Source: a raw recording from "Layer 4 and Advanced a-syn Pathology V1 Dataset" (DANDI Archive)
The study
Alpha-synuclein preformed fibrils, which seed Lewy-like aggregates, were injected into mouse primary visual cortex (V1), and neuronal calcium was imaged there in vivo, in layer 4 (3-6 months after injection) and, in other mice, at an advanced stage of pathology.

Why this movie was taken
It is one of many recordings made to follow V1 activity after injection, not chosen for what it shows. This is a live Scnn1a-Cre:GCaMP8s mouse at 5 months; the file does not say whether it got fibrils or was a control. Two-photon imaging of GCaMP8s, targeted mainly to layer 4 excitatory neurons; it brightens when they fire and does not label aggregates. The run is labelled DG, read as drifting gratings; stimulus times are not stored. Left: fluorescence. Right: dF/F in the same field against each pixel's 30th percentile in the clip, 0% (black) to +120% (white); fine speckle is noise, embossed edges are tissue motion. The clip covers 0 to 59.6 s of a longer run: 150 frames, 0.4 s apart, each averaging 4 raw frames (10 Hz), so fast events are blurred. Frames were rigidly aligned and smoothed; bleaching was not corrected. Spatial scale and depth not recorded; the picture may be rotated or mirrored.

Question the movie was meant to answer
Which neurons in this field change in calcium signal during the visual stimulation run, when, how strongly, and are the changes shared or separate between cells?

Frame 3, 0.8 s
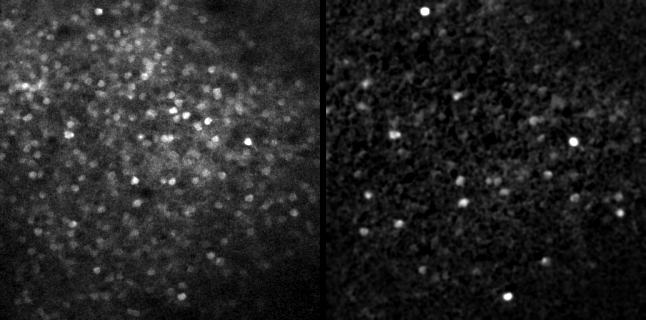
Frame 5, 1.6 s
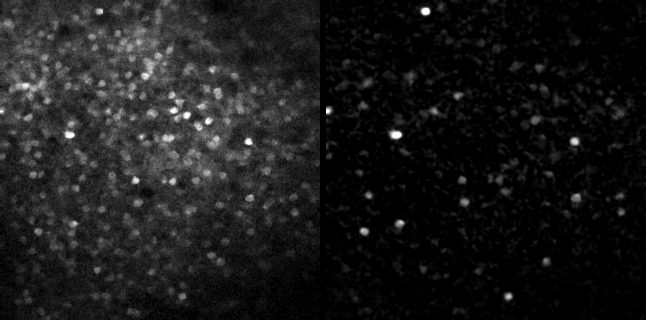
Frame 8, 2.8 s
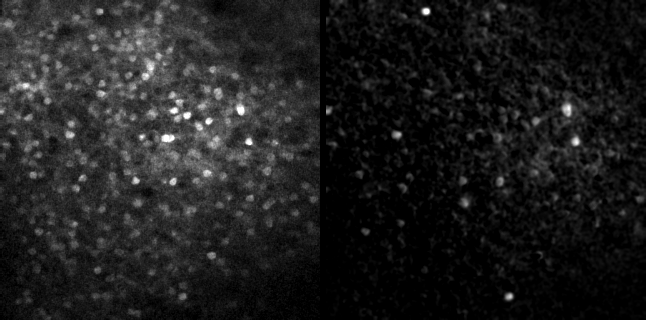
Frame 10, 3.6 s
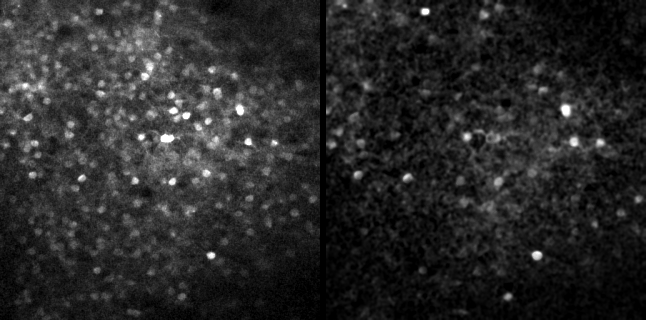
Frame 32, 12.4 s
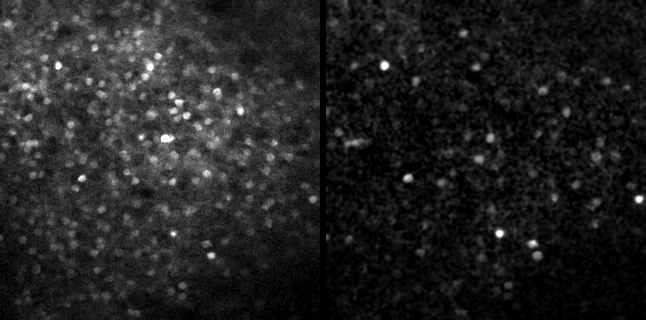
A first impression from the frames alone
A few neurons fire in the troughs of the shared beat, as offset or blank-phase cells would. Seen: the left-edge neuron brightens at 1.2-1.6 s, from 5.2 s and near 18 s, around field-wide lows at about 2, 6 and 17.6 s. The lower right cell brightens at 9.2-10.0 s, 18.4 s and 22.0 s, around lows at about 9.6, 17.6 and 21.6 s. Falling neuropil cannot contaminate a soma upward. Inference: these cells may respond to grating offset or the blank, or be disinhibited when the rest of the network quiets. This would be a functional class separate from the majority whose onsets follow the rising phase. Only three events per cell were noticed, so chance is possible.

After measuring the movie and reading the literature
A few V1 neurons fire as others quieten
In a mouse visual cortex whose overall glow rises and falls every four seconds, the two cells first noticed do not keep a reliable off-beat timing, but three others of 225 measured spots brighten in 13 or 14 of 15 cycles as the rest begins to dim, a candidate response to a stimulus ending that cannot be tested without the stimulus times.

The deciding test, aligning cells to grating onset and offset, cannot be made because stimulus times are not stored. What follows concerns timing relative to the field's own 4 s beat.

The field brightens and dims at 0.249 Hz, as a repeating grating cycle would make it, and most locked cells follow the rising half. The first reader proposed that two cells fire in the troughs as offset or blank cells.

Their events are real, reaching about +80 to +126%, present in raw and ring-subtracted traces and not explained by in-plane motion. Their timing is only partly as described. Relative to the local field minimum the edge cell's half-rises are -1.1, -1.0, -0.3 and about +0.7 s and the pair cell's are -0.4, 0.0, -0.2 and +0.5 s, with a smaller event elsewhere. Both share an event near 26 s on the rising phase, which the reader omitted, and both are nearly silent in the second half. Across cycles neither keeps a phase: 9 of 13 and 7 of 13 at best, p = 0.62 and 1.0, and early cycles do not predict later ones (3/7, 2/7). A functional class is not supported by these two cells.

Looking at all 225 ROIs turned up three better candidates, which the reader did not name. They rise as the field starts to fall in 14, 14 and 13 of 15 cycles, in unsubtracted fluorescence, while the surrounding ring rises in 3 of 15. Folded images show clean somata, 23-28% dF/F, without phase-locked motion. A phase chosen in the first six cycles held in 7/7, 5/7 and 5/7 of the rest. Averaging and smoothing blur time by about 0.4 s but would not make a soma rise as its ring falls.

The evidence against them is substantial. I set the 15-cycle window after seeing traces. With phase left free, none survives correction for 225 ROIs. A shared-shift null allows this many cells, only one passes cross-validation under both corrections, and only one satisfies a strict opposite-ring rule at its best alignment. The pattern did not clearly repeat in any of five other movies.

An OFF or blank response is my favoured explanation for the three cells, at about 45%; an early response to an unseen cycle start, chance with selection, and disinhibition remain. All of these causes are untested. OFF-preferring V1 cells and post-grating reactivation are already known, so even the favoured reading would be an ordinary example in layer 4. The record does not mention it, no paper was found, and nothing connects it to synuclein.

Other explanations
1. Early-onset cells: the display may start its cycle about 1 s before pooled neuropil rises. About 25% for the three. A calcium trough marks where firing resumes as well as where decay ends. The cells rise before the field has dropped, which does not exclude it.
2. Chance plus selection (by eye for the two, by post hoc window for the three). Main rival for the two. For the three about 15-20%: corrected single-cell p is not significant. Permuting onsets among cells gives 4-5 cells with all of at least 3 onsets near the trough against 0.3-0.4 expected, p<.001, 3 against 0.3 without the two; but shifting whole trains gives 2.3-2.5 expected, p .06-.16.
3. Disinhibition or release from suppression, about 10%; not separable here.
4. Neuropil over-subtraction: rejected, effects are present in raw fluorescence.
5. Motion or edge: in-plane motion at most 0.5 px, folded at most 0.1 px; z-motion not testable; the edge soma is cut by the frame.
6. Processing: averaging 4 raw frames and smoothing blur onsets by about 0.4 s, enough to alter the ordering of lags near zero (the pair cell) but not to make a soma rise while its ring falls. The 30th-percentile baseline affects only the displayed dF/F; I measured the fluorescence panel, converted from its 8-bit gamma display. The 60 s excerpt allows only 15 cycles and can make slow changes look like phase preference.
7. Pathology: untestable, injection status not given.

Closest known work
Nearest: PMC4537103 (opened, passages). Mouse V1 L2/3 neurons reactivate after a brief grating flash, for about 2 s. Same: firing after a grating has gone. Differs: L2/3, 17-50 ms flashes, orientation selective and preferentially in cells already active early. What would be left as new is only an example in Scnn1a layer 4 cells of this dataset, if the offset reading is right.
PMC9072422 (opened): ON and OFF cells in mouse V1, about 25% of data from layer 4, OFF most numerous (55%). Differs: sparse patches, no grating offset.
PMC7092962 (opened): gratings and blanks across depths to layer 4; passages found do not describe an offset class.
PMC6971207 (opened): Scnn1a layer 4 imaging with gratings and grey; familiarity, not offset.
PMC13585280, PMC13648356 (opened): passages found do not describe this.
PMC8643497 (opened): fibril-seeded mice, S1 L2/3 hyperactivity and synchrony.
That V1 has OFF and offset responses is established knowledge.

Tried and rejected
- Pooled onsets cluster on the rising phase (R 0.30, shuffle p<.0005): most cells follow the beat; 107 of 225 cells lock, 4 peak more than 1 s from the field peak.
- Within-cell phase consistency: p .064, borderline.
- Odd/even cross-validation: 5 of 225 cells pass per correction; one fall-phase cell under both.
- Block-shift null for the number of consistent cells: 3 seen, 1.5 expected, 97.5% = 12; not significant.
- Free-alignment per-cell null: best three do not survive x225.
- If locked cells had arbitrary phase, 62.5 opposite-to-ring cells would be expected; 1 is found. Opposite-phase cells are therefore rare, not an enriched group.
- Stimulus phase from raw frame number: no common clock across movies.
- Matching cells across the same mouse's movies: no registration peak (NCC 0.07-0.08).
- Movie 385: 11 cells reach the fall-window count but move with their ring, so not counted.
- A failed script was rerun.

